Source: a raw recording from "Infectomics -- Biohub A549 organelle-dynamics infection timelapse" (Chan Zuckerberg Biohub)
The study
Live A549 human lung adenocarcinoma cells carrying a fluorescent organelle reporter are imaged over time on Mantis, a correlative label-free and light-sheet microscope, to follow organelles with and without viral infection. With this marker, 8 fields of uninfected control and 8 of dengue virus infection were filmed.

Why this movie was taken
It is one dengue field (MOI 5, well B2) of that collection, not chosen for what it shows. Top panel: light-sheet fluorescence, green = SEC61B (endoplasmic reticulum). The archive lists a viral sensor (magenta), but this well shows only background there, so its cells appear to lack it; no channel reports which cells are infected. Bottom panel: label-free phase of the same field, one plane. 125 frames, 10 min apart, from 4 h to 24.67 h after infection (taking the archive's 'hours post perturbation' as the first frame); 0.189 µm per pixel. Fluorescence is a projection that may not span the full cell depth, shown with gamma 0.7 and fixed contrast; the brightest parts can saturate. Bleaching, drift and focus are uncorrected. Other fields of this well may overlap this one.

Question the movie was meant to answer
In a culture given dengue virus, what, if anything, happens to the SEC61B signal and to the cells' shape, movement and number over this period?

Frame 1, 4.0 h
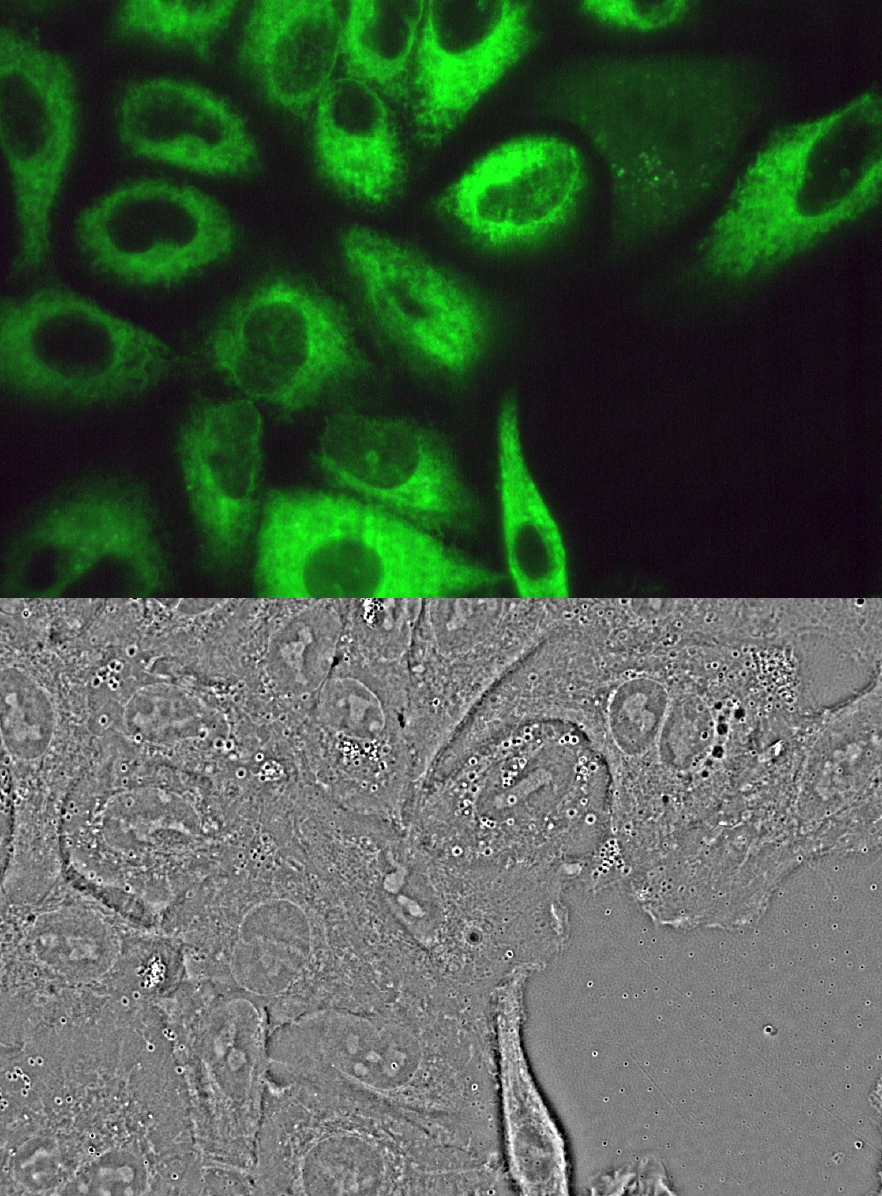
These are A549 lung epithelial cells, and the reporter marks their endoplasmic reticulum through SEC61B, a subunit of the Sec61 channel that passes newly made proteins into or across the ER membrane. The ER is continuous with the nuclear envelope. Dengue depends on this organelle: from other work, its RNA genome is translated at the ER into a membrane-spanning polyprotein, and its replication compartments are built from remodelled ER membrane. The movie asks whether ER distribution, cell shape, movement or number change from 4 to 24.67 h, without showing which cells are infected.

At 4 h the cells look like a healthy, adherent sheet bordering open substrate. SEC61B is densest around the nuclei and thins into a fine network at the periphery; rims and lines over several nuclei probably mark the envelope and its infoldings. Phase shows intact nuclei with clear nucleoli and refractile granules, probably lipid droplets or vesicles, and the cells spread well beyond their bright ER. Reporter level varies widely: a broad cell with apparently two nuclei is very dim with a few puncta, while its neighbour is bright. This probably reflects expression and cell thickness more than infection. A slender cell lies along the free edge. No cell is clearly dividing or dying, so this is the baseline, probably before extensive viral replication.

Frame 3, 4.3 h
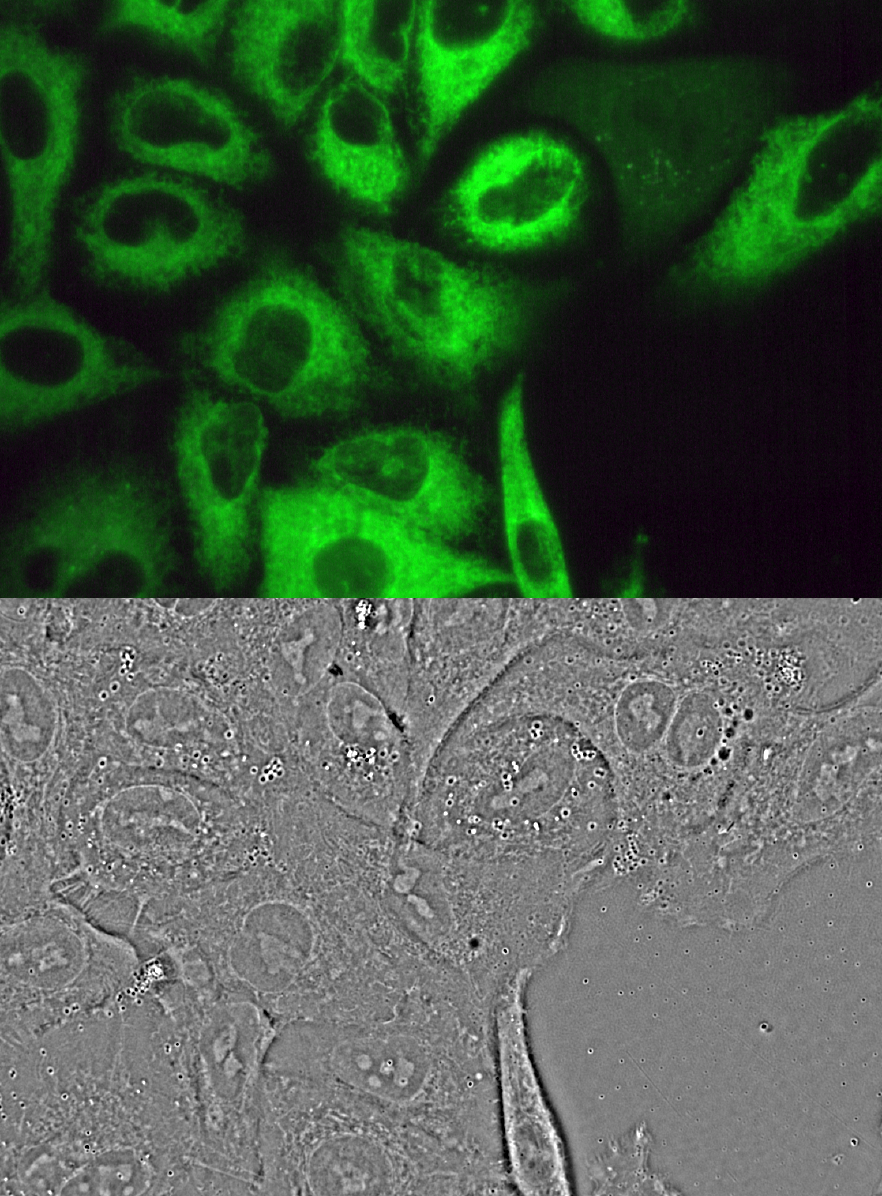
The cells are remodelling their edges and contacts within minutes while each keeps a continuous, perinuclear ER, so this looks like ordinary A549 motility rather than viral damage. In the cell at the centre of the sheet, SEC61B seems to broaden from a compact spindle toward the free edge. Phase, however, shows this cell's flat lamella already reaching that edge at 4.0 h, and its nucleolus keeps its place and shape. Faint peripheral ER is rising across the whole field, so the light sheet is probably settling onto thin ER that was already there, with little real ER transport.

On the opposite side of the sheet, neighbouring cells pull apart. A cleft opens between them, crossed by thin strands that are probably retraction fibres still anchored where the membranes adhered. At the bottom of the open substrate, a ruffled cell edge pushes into view by 4.2 h and is narrower and spikier by 4.3 h, with SEC61B now inside it. That suggests actin-driven protrusion followed by partial withdrawal. The slender edge cell hardly moves, and no cell divides or dies.

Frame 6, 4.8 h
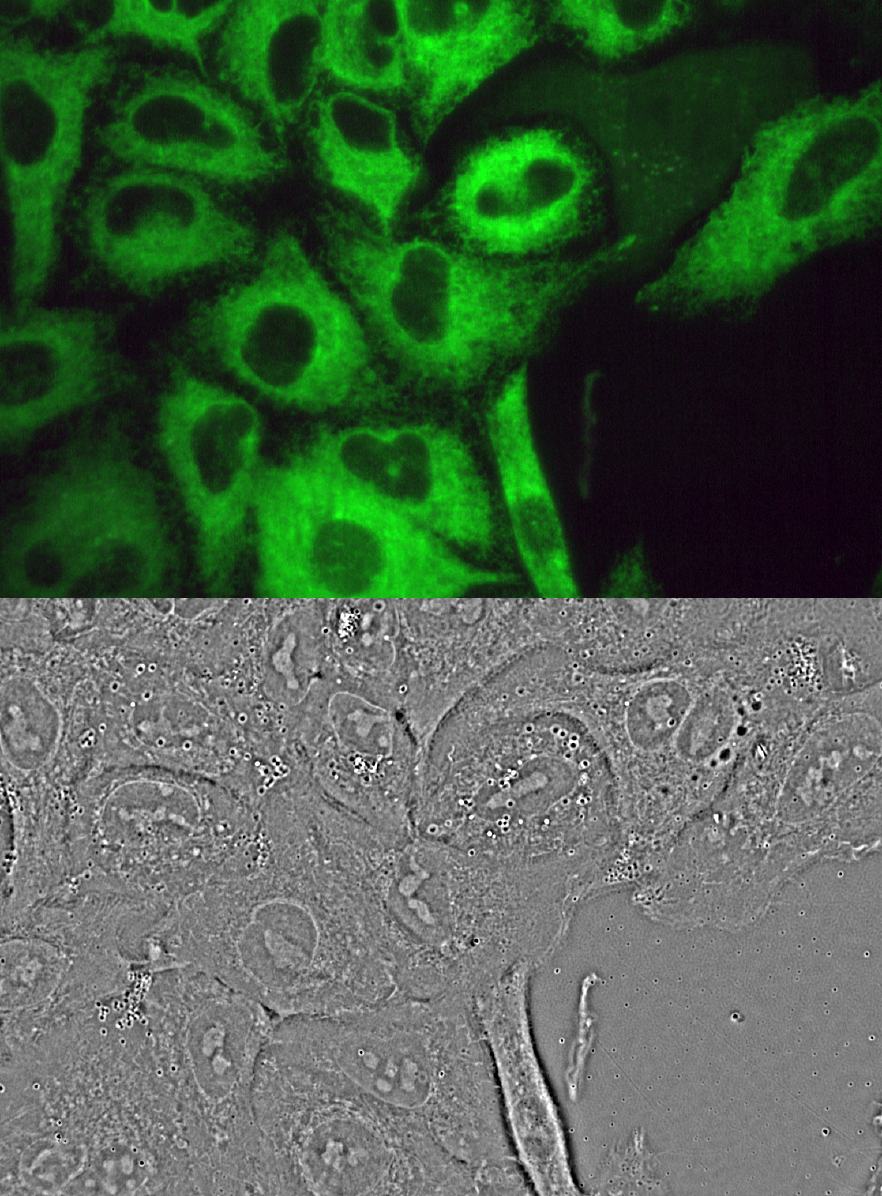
The sheet is resealing a contact while its border cells keep adjusting, so motility still dominates and nothing points to viral damage. The cleft noted earlier shrinks and its strands disappear by 4.7 to 4.8 h, so that separation was transient, probably because the neighbours' lamellae advanced and re-adhered.

The central cell's ER becomes visible in its lamella: SEC61B appears as a small spot near the dim binucleate cell at 4.5 h and as a tapering arm by 4.8 h. The lamella was already there in phase, and faint peripheral ER comes up across the field, as it does in uninfected fields over the same hour. The network was therefore probably present and coming into the imaged plane, although some ER may also have moved out along microtubules. The slender edge cell does broaden, since its pointed end blunts in phase as well, consistent with spreading. Nuclear gaps look darker and cleaner in several cells at once, again more likely a focal shift than envelope remodelling.

A ribbon with weak SEC61B appears on the bare substrate between 4.7 and 4.8 h. It is probably a shed fragment or a thin cell that landed there; its origin is not seen. No division or death is evident.

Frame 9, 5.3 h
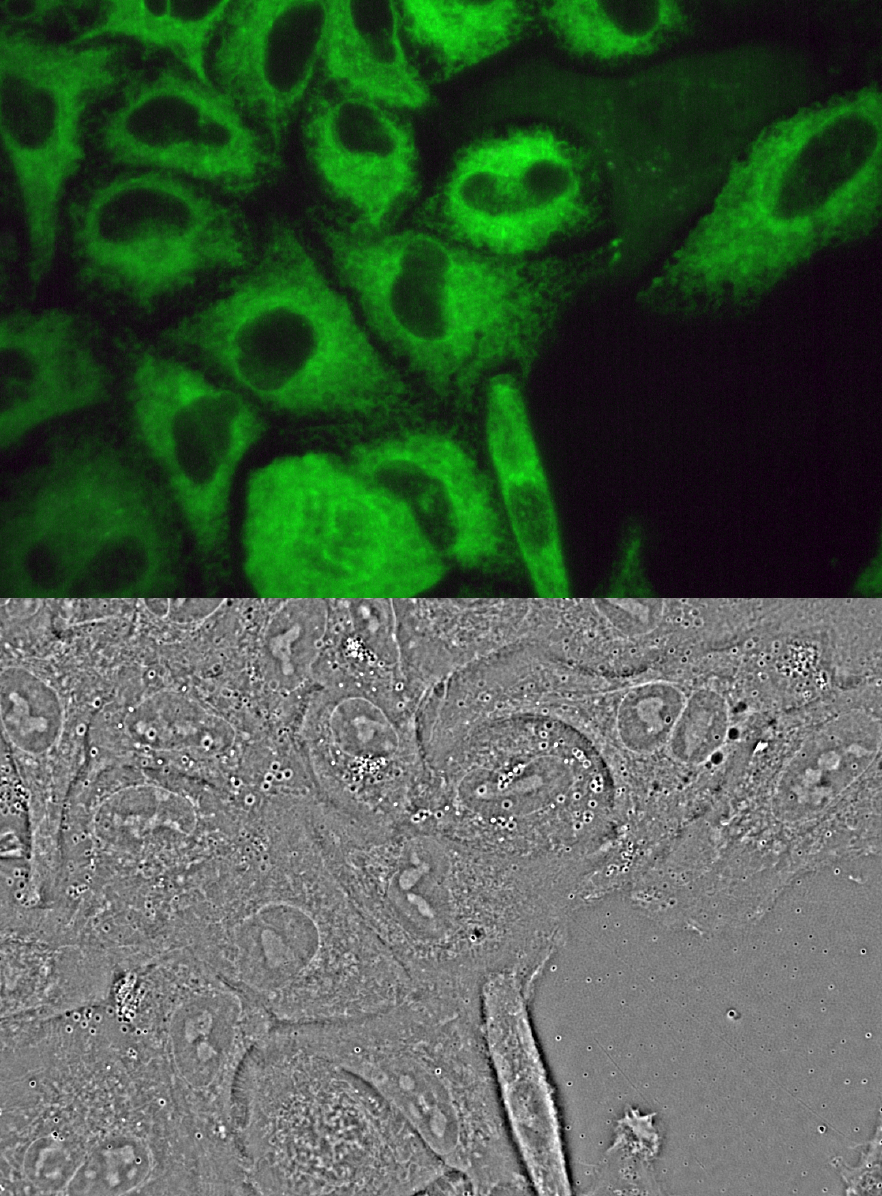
The bright cell at the bottom of the sheet is entering mitosis. It pulls in its pointed arm toward the slender edge cell and becomes compact as its margin peels from the neighbours. Its nucleus still excludes SEC61B at 5.2 h, but by 5.3 h the gap is lost and curved ER bands cross that region. Phase also loses the nuclear outline there, so the envelope has probably broken down within one 10-min interval, letting ER membranes into the former nuclear space; a focal shift alone would not explain the rounding too. The adjacent cell's nucleus is squeezed into a crescent, probably by this rounding.

Cell cycling therefore continues at 5.3 h, although this cell's infection status is unknown. Elsewhere the perinuclear ER is steady. The central cell's thin ER arm fades to puncta near its tip while its lamella stays in place, so the ER there has thinned or slipped out of the imaged plane and the cell edge has not withdrawn. The ribbon was gone by 5.0 h, so it was probably loose debris, not a cell that had settled.

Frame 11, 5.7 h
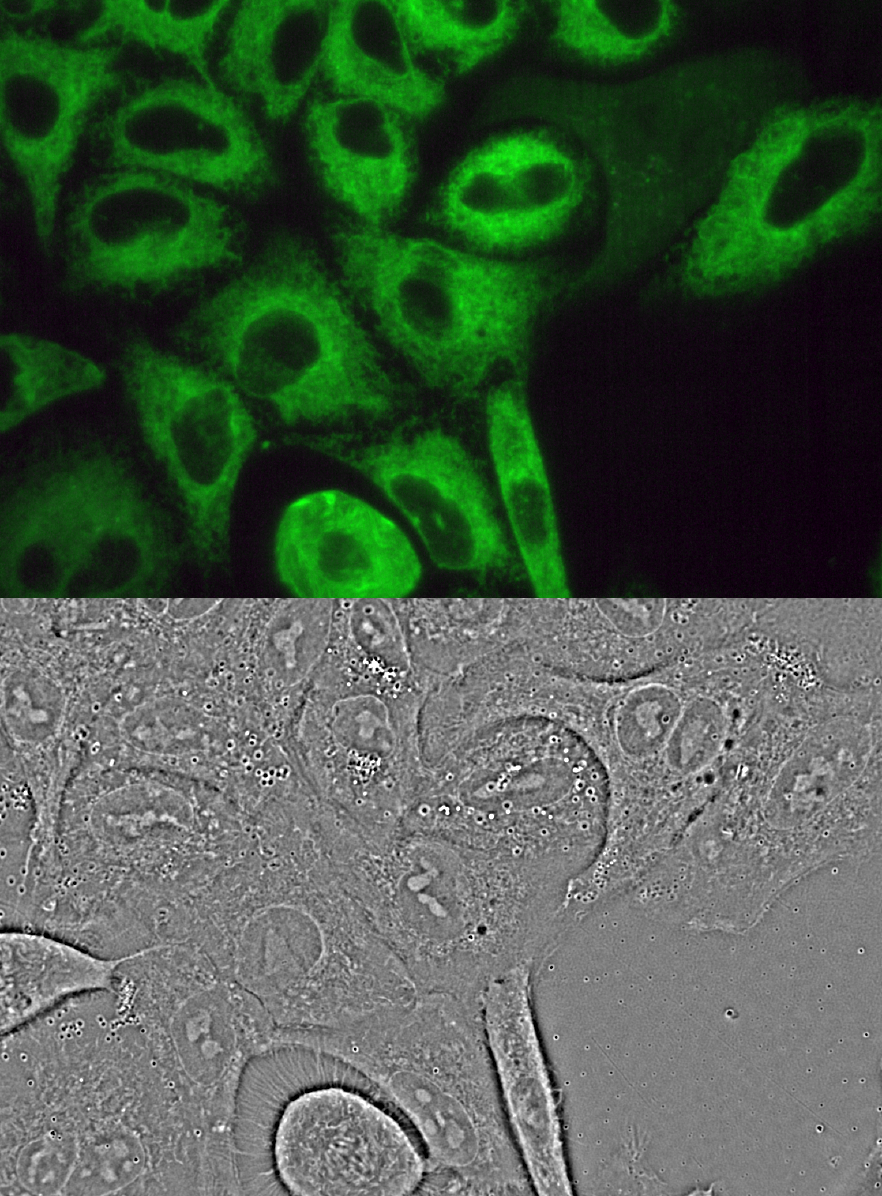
The dividing cell has gone from entering mitosis to nearly full rounding. Its body shrinks away from its neighbours by 5.5 h and is smaller and rounder by 5.7 h, leaving fine radial retraction fibres that keep it anchored, and in other cells guide respreading. SEC61B now forms a dense outer zone with bright patches near the cortex around a dimmer core, and phase shows no nuclear outline. This supports envelope breakdown: the ER is probably being cleared from the spindle and chromosomes, neither of which is labelled. The neighbour's crescent nucleus rounds out as the pressure lifts, confirming that it was deformed mechanically.

A second cell, flat at the sheet's far edge, is probably entering mitosis too. Its nuclear gap was clear at 5.2 h and mottled at 5.3 h; by 5.7 h the body has contracted into a thick wedge trailing a thin strand, coarse ER bands cross the region at the field's edge, and phase no longer outlines a nucleus. Tail retraction could mimic this, because much of the cell lies outside the field. The spiky edge on the open substrate flattens and loses its SEC61B, completing its withdrawal. Blur at 5.5 h is defocus; ER elsewhere is little changed.

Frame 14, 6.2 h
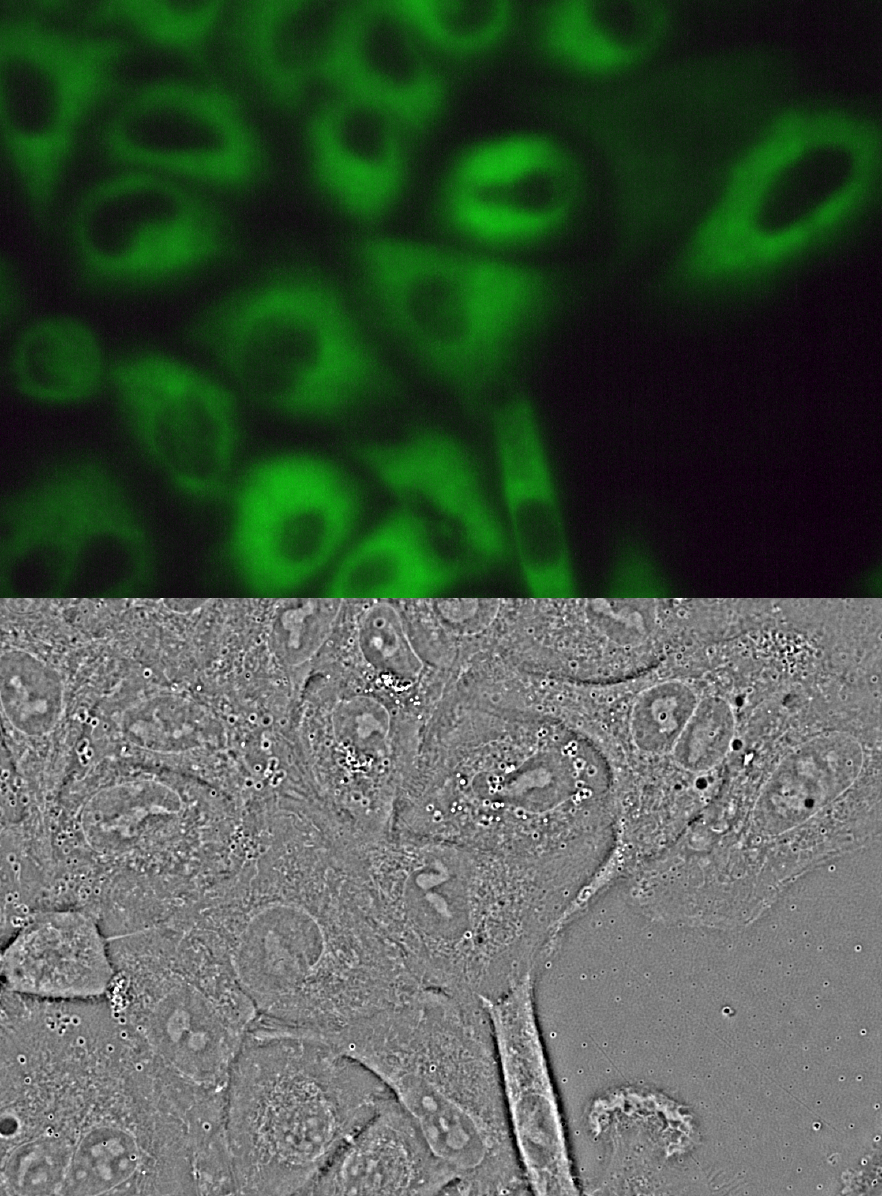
The mitotic cell has divided, and its two daughters are rebuilding interphase architecture. Between 5.7 and 5.8 h one rounded body becomes two separate cells, so anaphase and furrowing fit within about one frame interval, roughly 30 min after apparent envelope breakdown. At 5.8 h SEC61B fills most of each daughter and extends into spiky margins where the retraction fibres lay. By 6.0 h both have flattened into the vacated space, probably re-adhering along those tracks. Central SEC61B-poor areas become clearer, suggesting that ER membranes are re-enclosing the chromosomes, though neither DNA nor envelope closure is marked.

The contracting cell at the sheet's far edge has probably divided in parallel. It is a round body with radial fibres at 5.8 h, then a small sphere drawn fully into view at 6.0 h, and an angular, granular, re-spreading cell by 6.2 h. That sequence matches a daughter whose sister lies outside the field, although no furrow is seen. The ruffled edge on open substrate returns, so its earlier withdrawal was temporary. Softened ER at 6.2 h is defocus. Division succeeds here, but infection status remains unknown.

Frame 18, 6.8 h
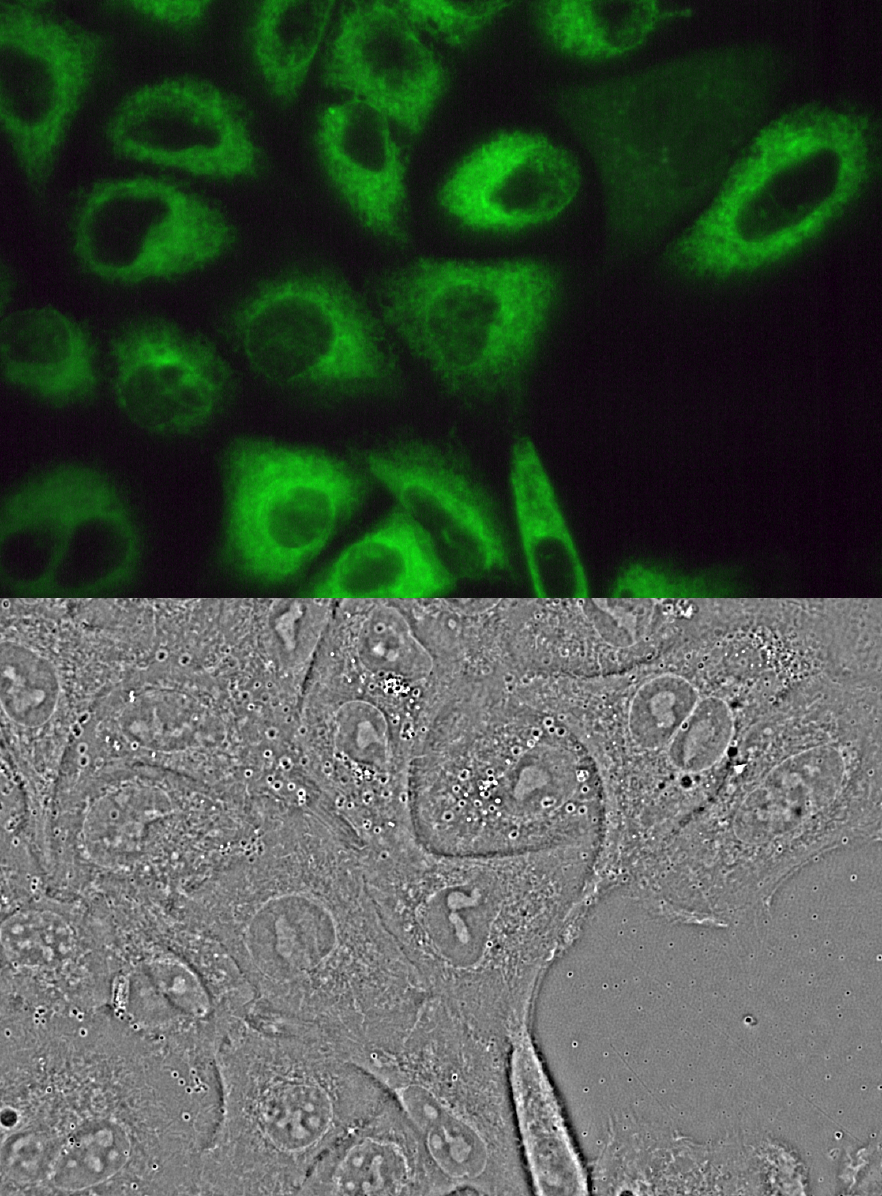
The daughters are finishing their return to interphase while neighbours adjust to the changing space. Each now has a rounded nuclear gap edged by SEC61B, and phase shows an outlined nucleus with many small nucleoli, as expected when nucleoli reassemble before fusing into fewer, larger bodies. The re-spreading cell at the sheet's far edge follows the same course: SEC61B encloses a round nuclear gap at 6.3 h, and phase shows many small nucleoli by 6.5 h. This supports its being a new daughter with a sister outside the field.

The cell beside it becomes compact between 6.5 and 6.8 h, and ER bands cross its nuclear region around small gaps. Phase still shows a nucleus with nucleoli, so crowding by the spreading neighbour or nuclear folding is as plausible as early mitosis. The slender edge cell withdraws and tapers its sheet-facing end, probably as adhesions there release. A SEC61B-positive cell advances at the bottom of the open substrate. Sharper ER since 6.2 h is refocusing; nothing points to viral damage.

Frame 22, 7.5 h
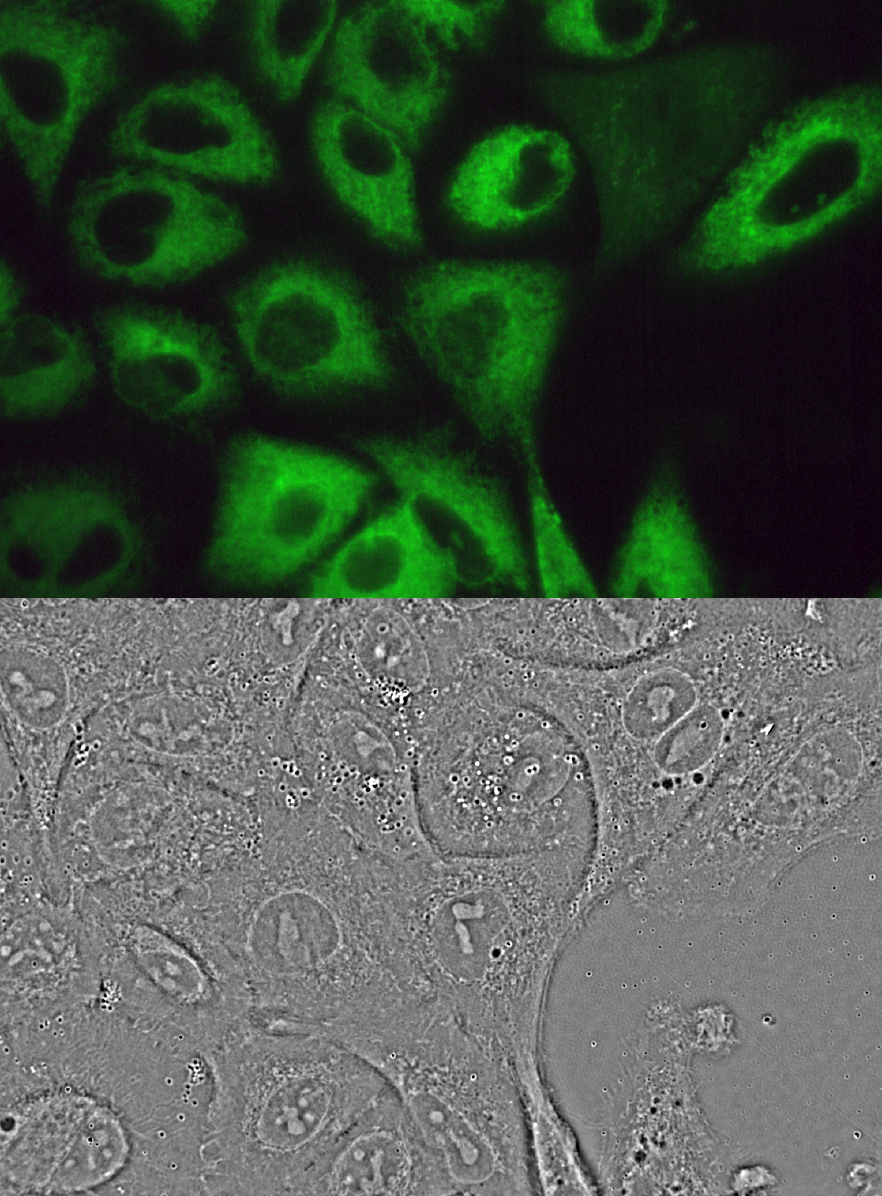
The cell entering the open substrate is now migrating along the sheet's free edge, and its ER follows its leading lamella. Phase shows a ruffled front ahead of the body by 7.0 to 7.2 h, while SEC61B fills a blunt wedge by 7.3 h that becomes a tapered body by 7.5 h but still stops short of the front. Actin-driven protrusion probably leads, with ER drawn in behind along microtubules.

The slender edge cell slides the opposite way: its nucleus leaves the field and its tip thins, gaining SEC61B puncta. The central cell stretches an ER arm along this edge to meet it, probably through an adhesion between them.

The compact cell on the sheet's far side keeps a nucleus with nucleoli and regains a clearer nuclear gap, so crowding or nuclear folding now fits better than early mitosis. The cell with two nuclear gaps nearby develops a sharp, rounded border around its nuclear region by 7.5 h, perhaps thickening or early rounding. ER elsewhere looks ordinary.

